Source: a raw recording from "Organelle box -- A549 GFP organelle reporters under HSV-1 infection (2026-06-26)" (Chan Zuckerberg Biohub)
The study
Live A549 human lung adenocarcinoma cells, each well carrying one GFP-tagged organelle marker (NPM1, H2BC21, SLC3A2, ACTB, G3BP1 or CLTA), are left uninfected or given mCherry-tagged herpes simplex virus 1 (HSV-1) at MOI 3, and imaged by spinning-disk confocal.

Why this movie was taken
It is one of 32 infected fields for CLTA, a marker for clathrin-coated vesicles; 9 uninfected fields (well A6) are the control. The collection follows organelle reporters during infection; this field was not chosen for what it shows. Top left: CLTA-GFP, maximum projection that may not span the cells' whole depth. Top right: label-free phase, one plane. Bottom left: viral mCherry, which reports infected cells, one plane. Bottom right: Hoechst (DNA), one plane. Seven frames, at 0, 3, 6, 9, 12, 15 and 18 h after virus was added; 0.352 µm per pixel. Fluorescence is shown at fixed contrast with gamma 0.7, and the brightest parts can saturate. Bleaching, drift and focus are uncorrected. Cells can move, divide or detach unseen between frames. Fields of one well may overlap.

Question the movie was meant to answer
Do the CLTA-GFP pattern, cell shape, DNA stain and viral mCherry signal change over 18 h after virus addition, and if so, when and in which cells?

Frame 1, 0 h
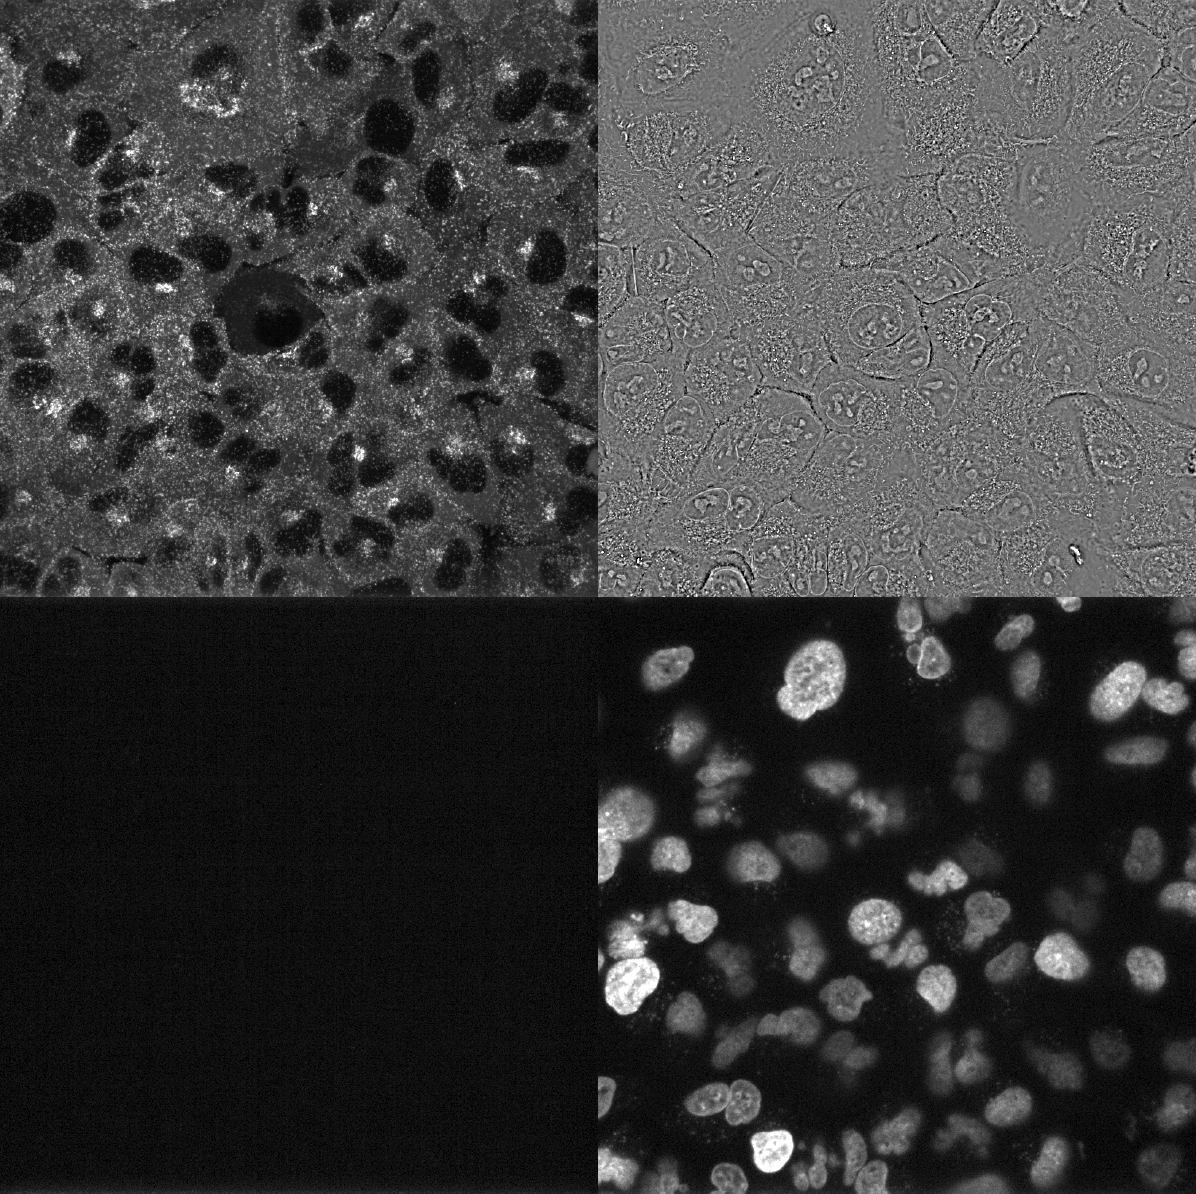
A confluent sheet of A549 lung epithelial cells is running its normal membrane traffic. Clathrin light chain A is part of the three-legged clathrin triskelions that assemble into coats, budding vesicles from the plasma membrane during endocytosis and from the trans-Golgi network and endosomes during sorting. Both pools are probably represented here: CLTA-GFP forms fine puncta across the cytoplasm and brighter clusters beside many nuclei, where the trans-Golgi and recycling endosomes usually lie, over a diffuse haze that is probably unassembled clathrin. One central cell has only a faint, smooth signal although its nucleus and nucleoli look intact, so it probably expresses little of the tagged protein.

The experiment asks how this machinery fares once HSV-1 takes over. In other work, the virus delivers its DNA to the nucleus, builds replication compartments that displace host chromatin, and uses Golgi and endosomal membranes to envelope new particles.

For now the cells show no sign of infection. Viral mCherry is absent, as expected before viral genes are expressed, phase shows flat, adherent cells with distinct nucleoli, and Hoechst shows textured chromatin. Several nuclei are already lobed, fragmented-looking or very large, so those shapes alone cannot later be credited to the virus.

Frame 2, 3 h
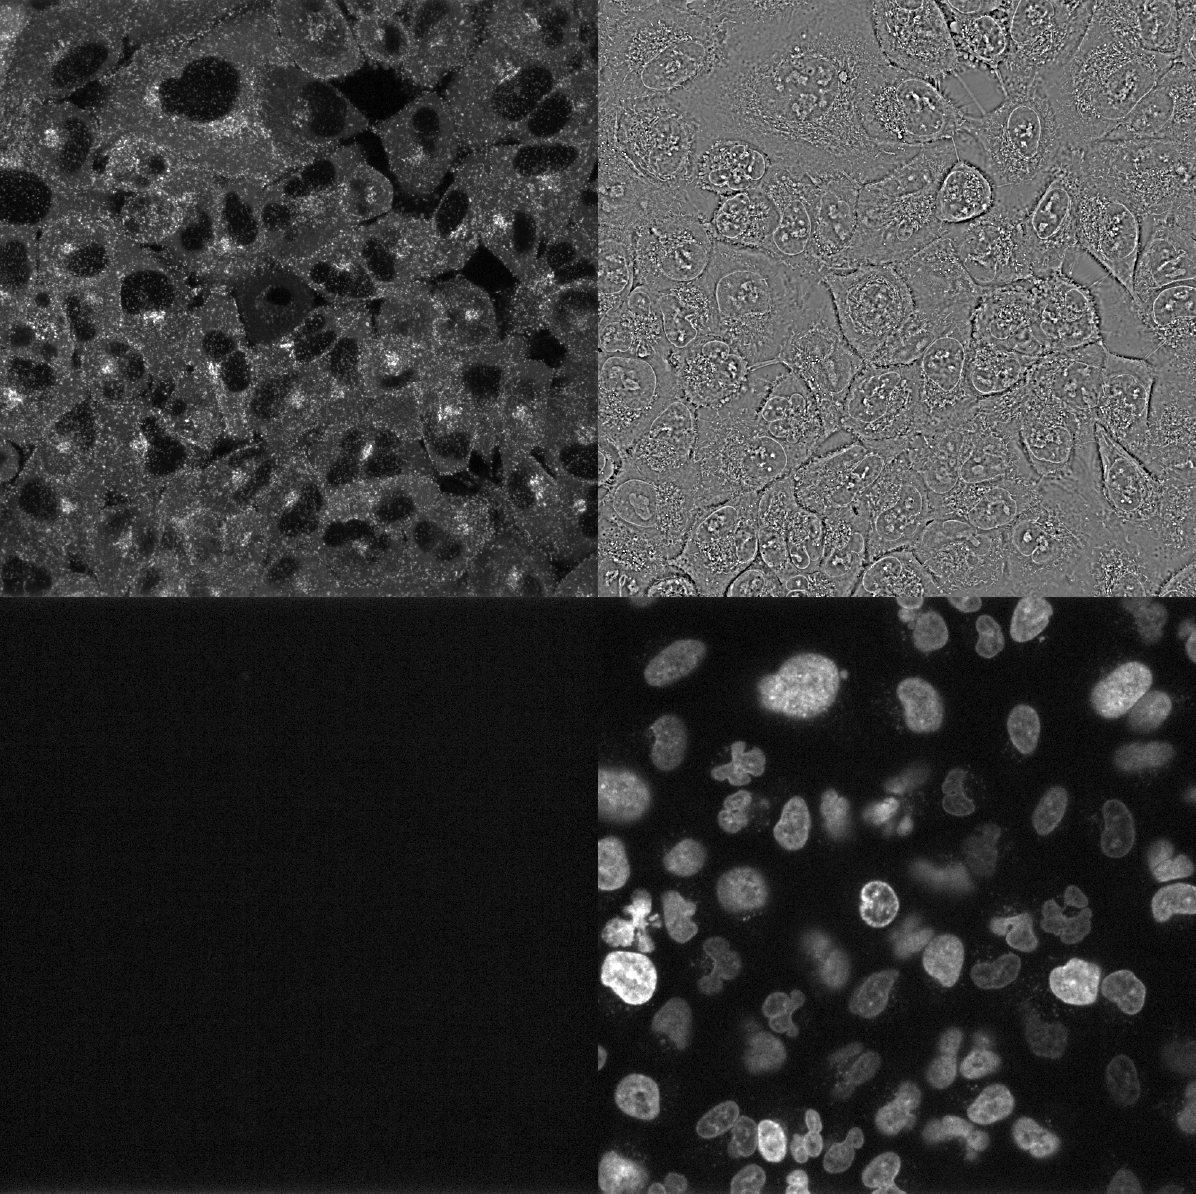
The sheet is loosening before any virus reports itself. Some cells have pulled their margins in, opening bare gaps that contain neither CLTA-GFP nor cell texture in phase, and several bodies look taller and more sharply outlined. Uninfected cells went the other way: over the same 3 h they spread into their gaps in three fields. Early infection is therefore a likelier cause than routine migration, although the control well started sparser and this first opening is small, from about 6 to 8% of the field. A focus shift probably adds to the crisper outlines and nuclear rims.

Viral mCherry is still absent, which does not exclude entry or early gene expression, since the reporter needs time to accumulate. Clathrin traffic looks intact: most cells keep their puncta and juxtanuclear clusters, though in the giant cell the cluster appears more dispersed.

The clearest nuclear change is in the CLTA-poor central cell. Its nucleus has shrunk, and its DNA now lines the envelope and surrounds dark interior areas. In other cells, replication compartments coalesce around 4 h and chromatin is clearly peripheral by 8 h [PMC6832731], so shrinkage in a single cell this early fits stress or early death better.

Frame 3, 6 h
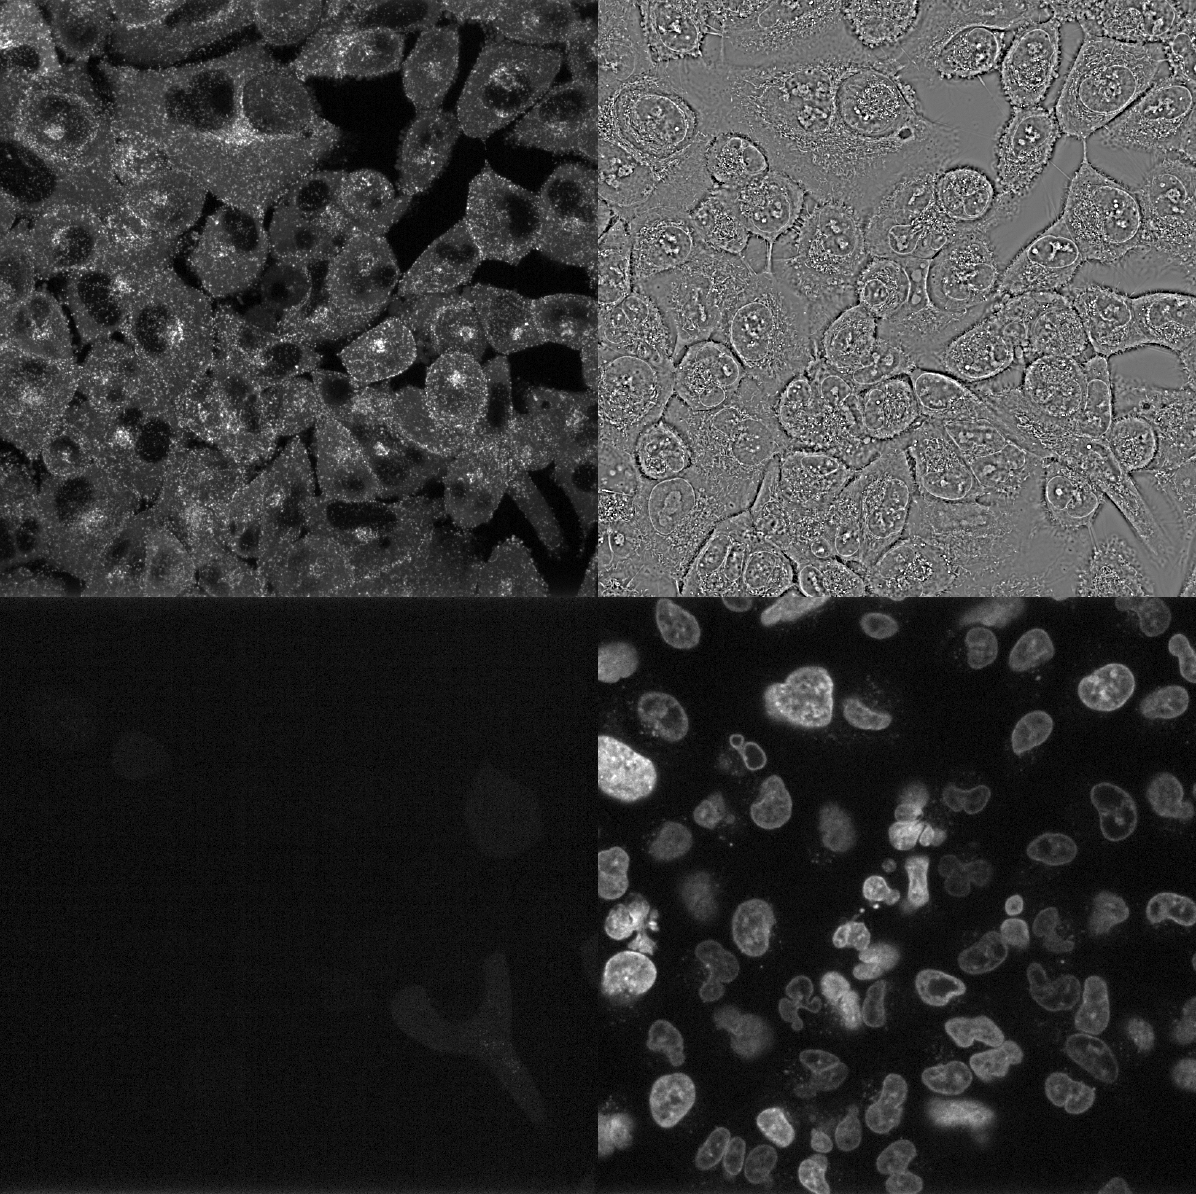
HSV-1 gene expression has become visible. Viral mCherry now faintly fills a few cells: two in the upper left, one beside the widening gap on the right, and a branched patch of probably overlapping, elongated cells at lower right. The patch and one upper-left cell already hold fine mCherry granules. In several of these cells the nucleus has changed too, with Hoechst confined to a thin rim and a few islands around dark interiors. That pairing suggests replication compartments pushing host chromatin outward. One cell between the patch and the center has a similarly hollow nucleus but no clear mCherry, so the reporter may lag.

The CLTA-poor cell still lacks mCherry, and its nucleus is smaller and budded, with bright specks nearby. It has rounded up but keeps a sharp outline and a bounded nucleus in phase, so it is probably stressed; death is possible but not shown.

Clathrin traffic persists in the mCherry-positive cells as puncta. The giant cell again has a bright cluster between its nucleus and a neighboring one, so its apparent dispersal did not last.

Gaps widen to about 13% of the field, even beside mCherry-negative cells, whereas uninfected sheets are still filling in. Retraction therefore does not track reporter signal, but it does accompany exposure to virus.

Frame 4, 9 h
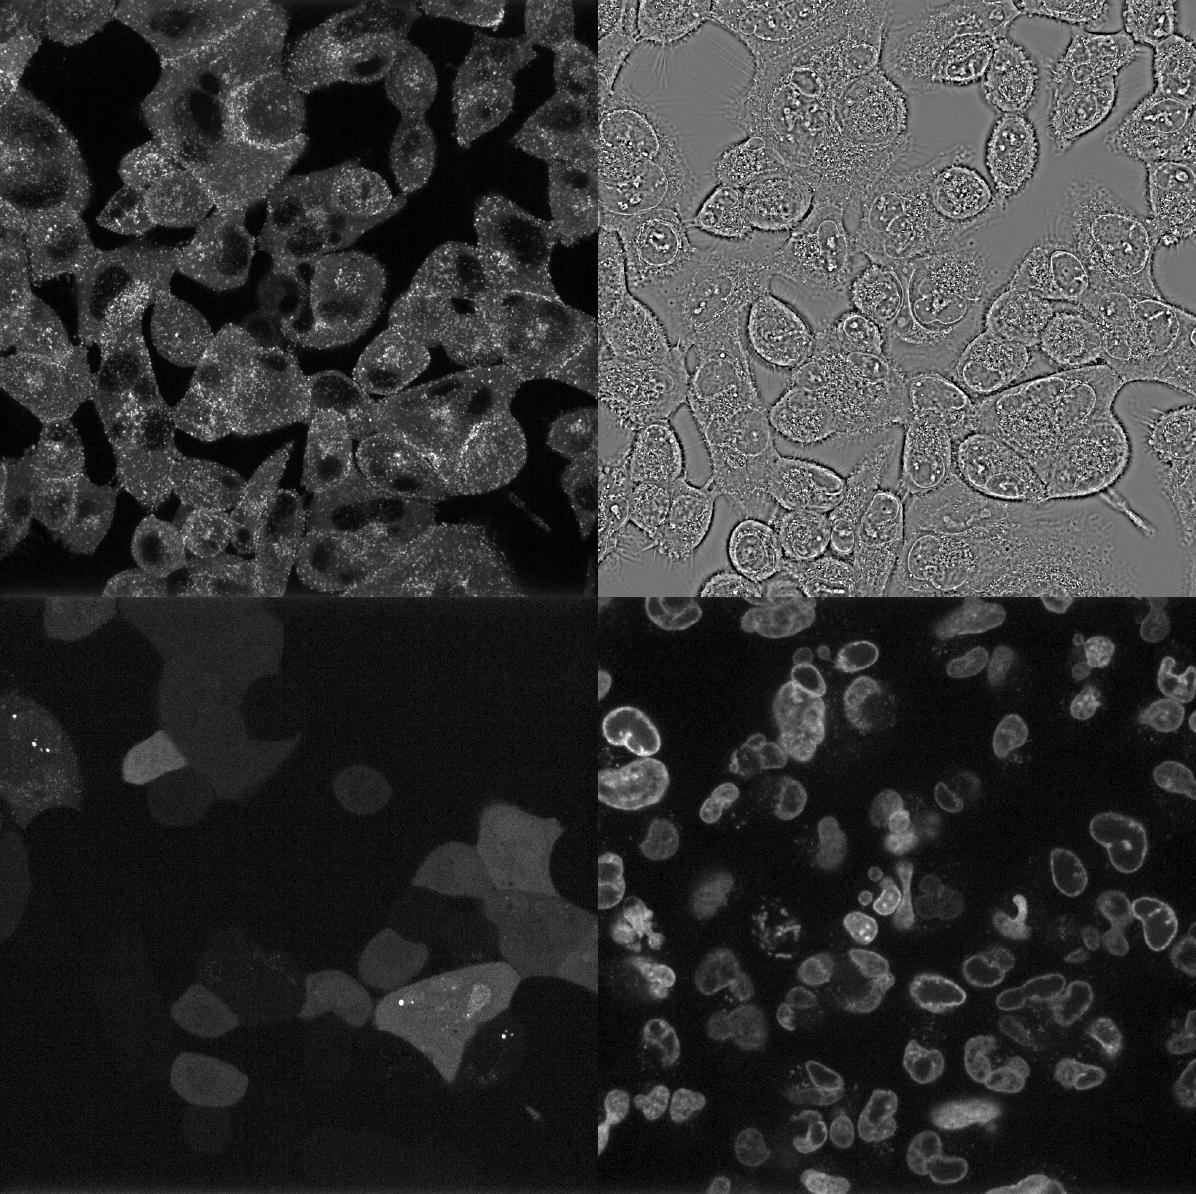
HSV-1 gene expression is now climbing quickly but unevenly. Viral mCherry fills more than a dozen cells, including the giant cell, while the rounded neighbor it wraps stays negative. The cell with a hollow nucleus but no clear reporter at 6 h is now positive, supporting a reporter lag. Several positive cells on the right have Hoechst pressed into thin rims, as expected if replication compartments are expanding. The brightest cell concentrates mCherry in one nucleus and in bright specks, and the dim round cell beside it has bright specks too, so these viral assemblies or reporter aggregates do not require a high reporter level.

The giant cell has probably fused with a small rounded cell that a gap separated from its upper edge at 6 h. The gap has closed, mCherry runs at one level through both, and small rimmed nuclei now accompany the large lobed one, although nuclear budding could supply some of them.

Clathrin puncta persist, but some juxtanuclear clusters have loosened. The giant cell's bright cluster now follows the border with its neighbor as an arc of puncta, perhaps because infection disperses Golgi and endosomal membranes.

The sheet has broken into islands, and the branched positive patch has contracted, leaving a thin trailing process. Positive and negative cells both border the gaps. One mCherry-negative cell has rod-like chromatin pieces without a nuclear rim, probably a disordered mitosis, though death is possible.

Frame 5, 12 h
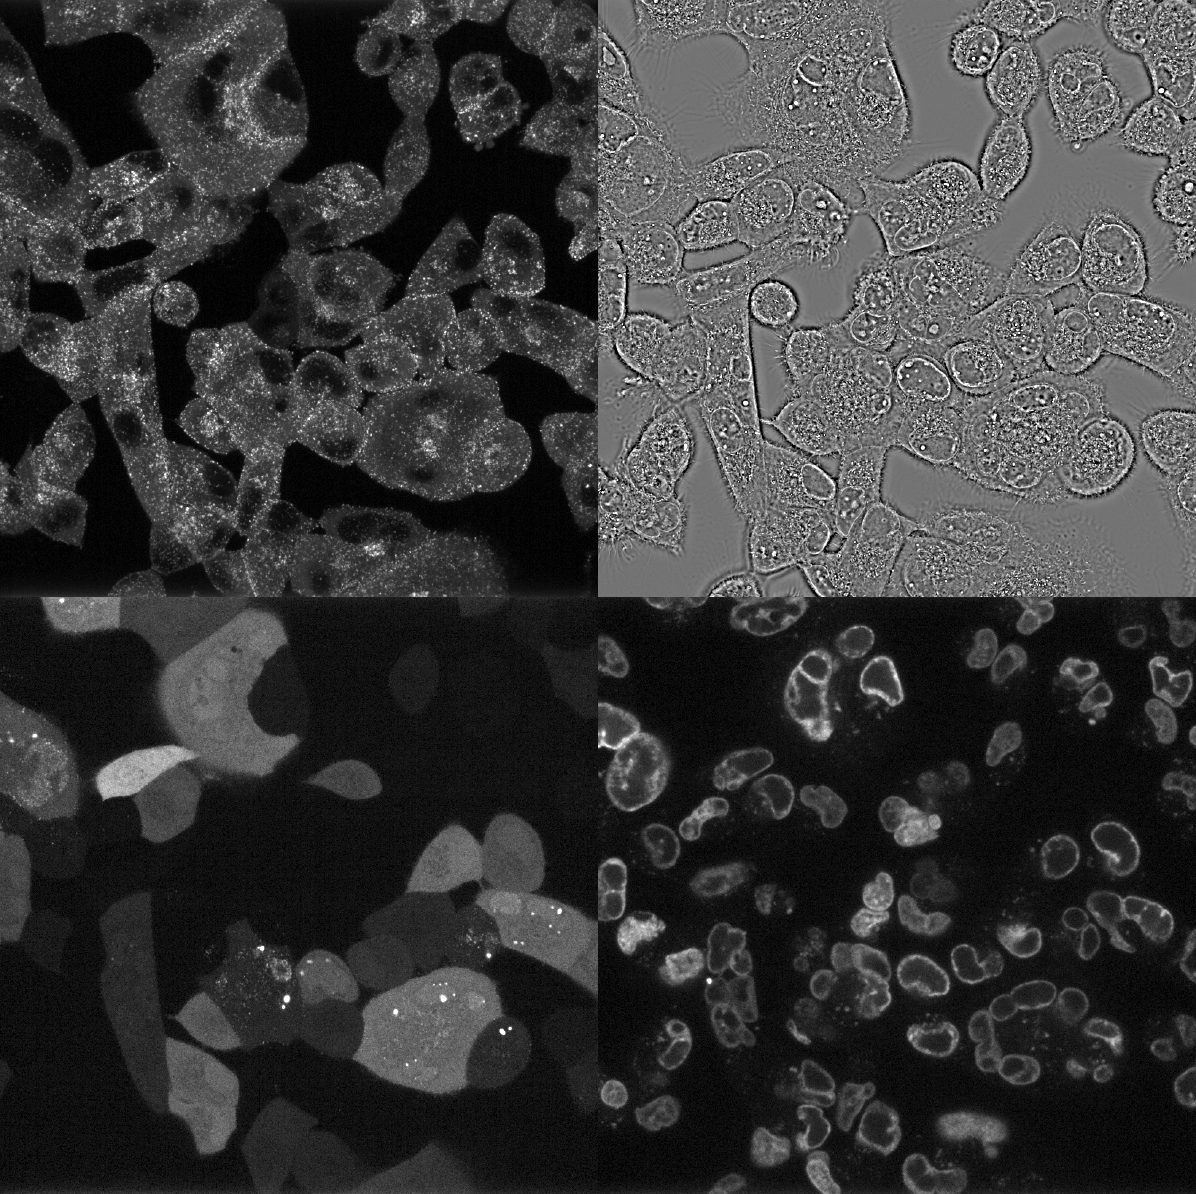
HSV-1 gene expression has spread to most of the sheet. Viral mCherry brightens in cells that were already positive and appears faintly in many new ones, including the giant cell's rounded neighbor. Both of these cells now have Hoechst pressed to the nuclear rim, consistent with expanding replication compartments; about half of the nuclei across the field look hollow, against almost none in uninfected fields. Some cells show mottled nuclear mCherry and more bright specks, which still could be viral assemblies or aggregates.

The brightest cell at lower right has probably fused with an adjoining cell. Its mCherry now fills that neighbor's former area, and several nuclei ring a central CLTA cluster. Viral glycoproteins can drive such fusion, though it is rare with ordinary HSV-1 [PMC5962101] and overlap is possible.

Clathrin puncta persist. The giant cell's have regathered into a dense band beside its neighbor despite rising mCherry, weakening my suggestion that infection was dispersing its membranes.

The mCherry-negative cell with rod-like chromatin has rounded into a small sphere with faint, clumped DNA. It keeps a smooth edge and bright CLTA puncta, without blebs or fragments, so a stalled mitosis and early death both remain possible.

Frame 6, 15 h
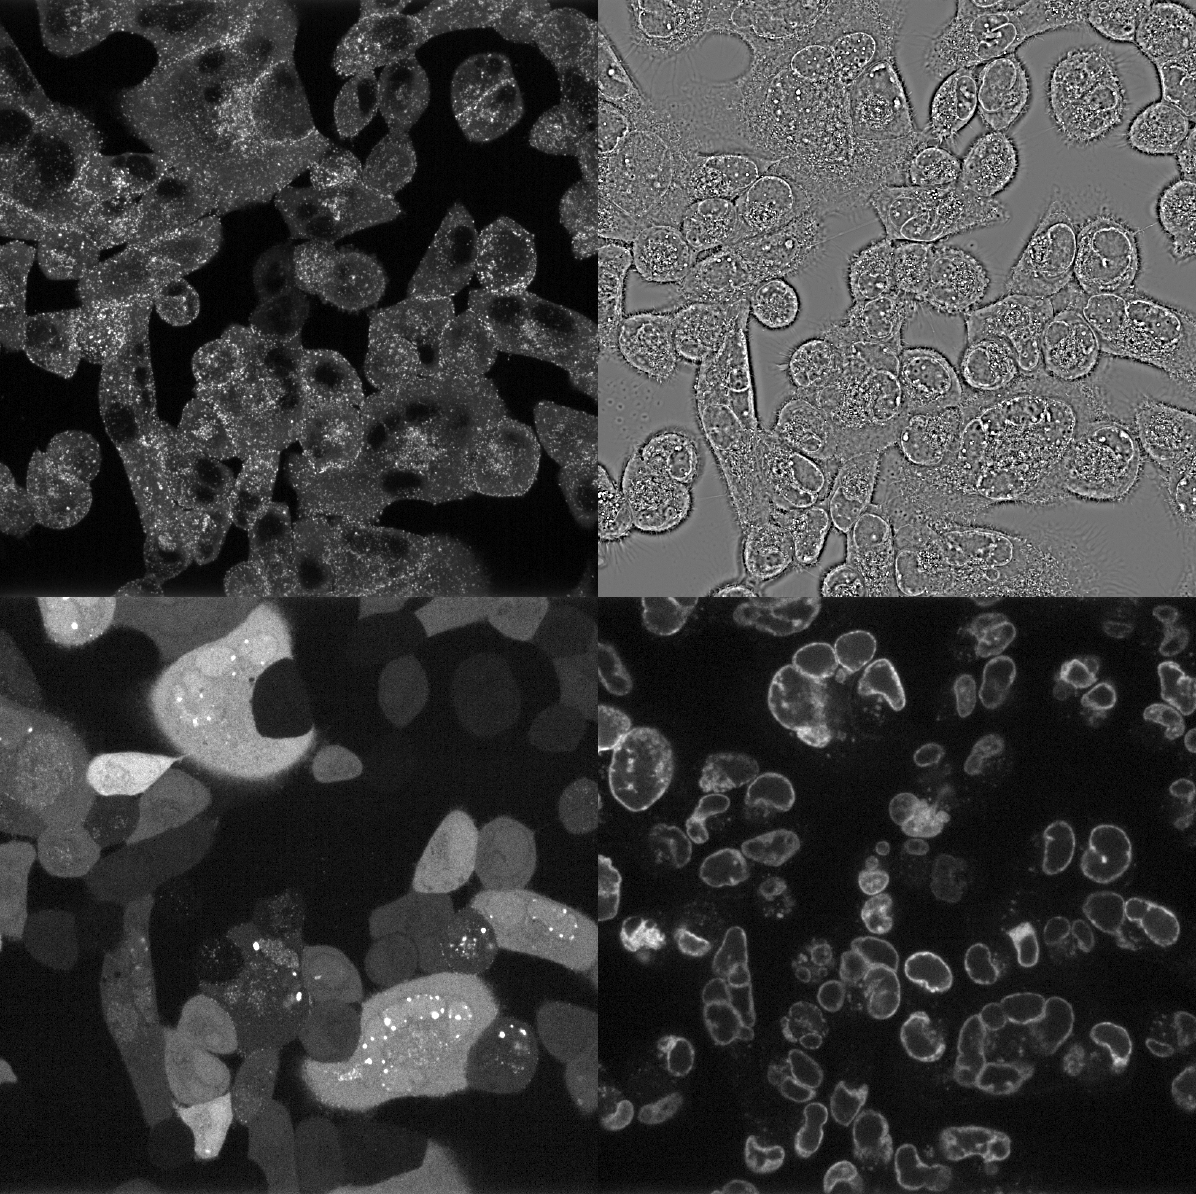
HSV-1 infection is deepening in cells already expressing viral genes while more cells join late. Viral mCherry has roughly doubled in the giant cell and now appears in several upper-right cells that were near-negative, including a multilobed cell that has rounded up. The giant cell's rounded neighbor has barely brightened despite its hollow nucleus, so nuclear remodeling and reporter level are poorly coupled.

In the fused cell, mCherry specks have multiplied on and around the ring of nuclei, and the giant cell has gained them in and beside its own nuclei. This fits viral assemblies or reporter aggregates building up with expression. Most mCherry-positive nuclei now keep Hoechst in thin rims, as expanding replication compartments would produce.

Clathrin puncta persist. The fused cell's CLTA cluster is looser, while the giant cell keeps its dense patch beside its neighbor although its viral expression is among the highest in the field. High expression therefore does not by itself scatter these membranes.

The small sphere that had rod-like chromatin now shows a rimmed nucleus forming and a few faint mCherry specks. Rebuilding a nucleus points to exit from a failed mitosis rather than death.

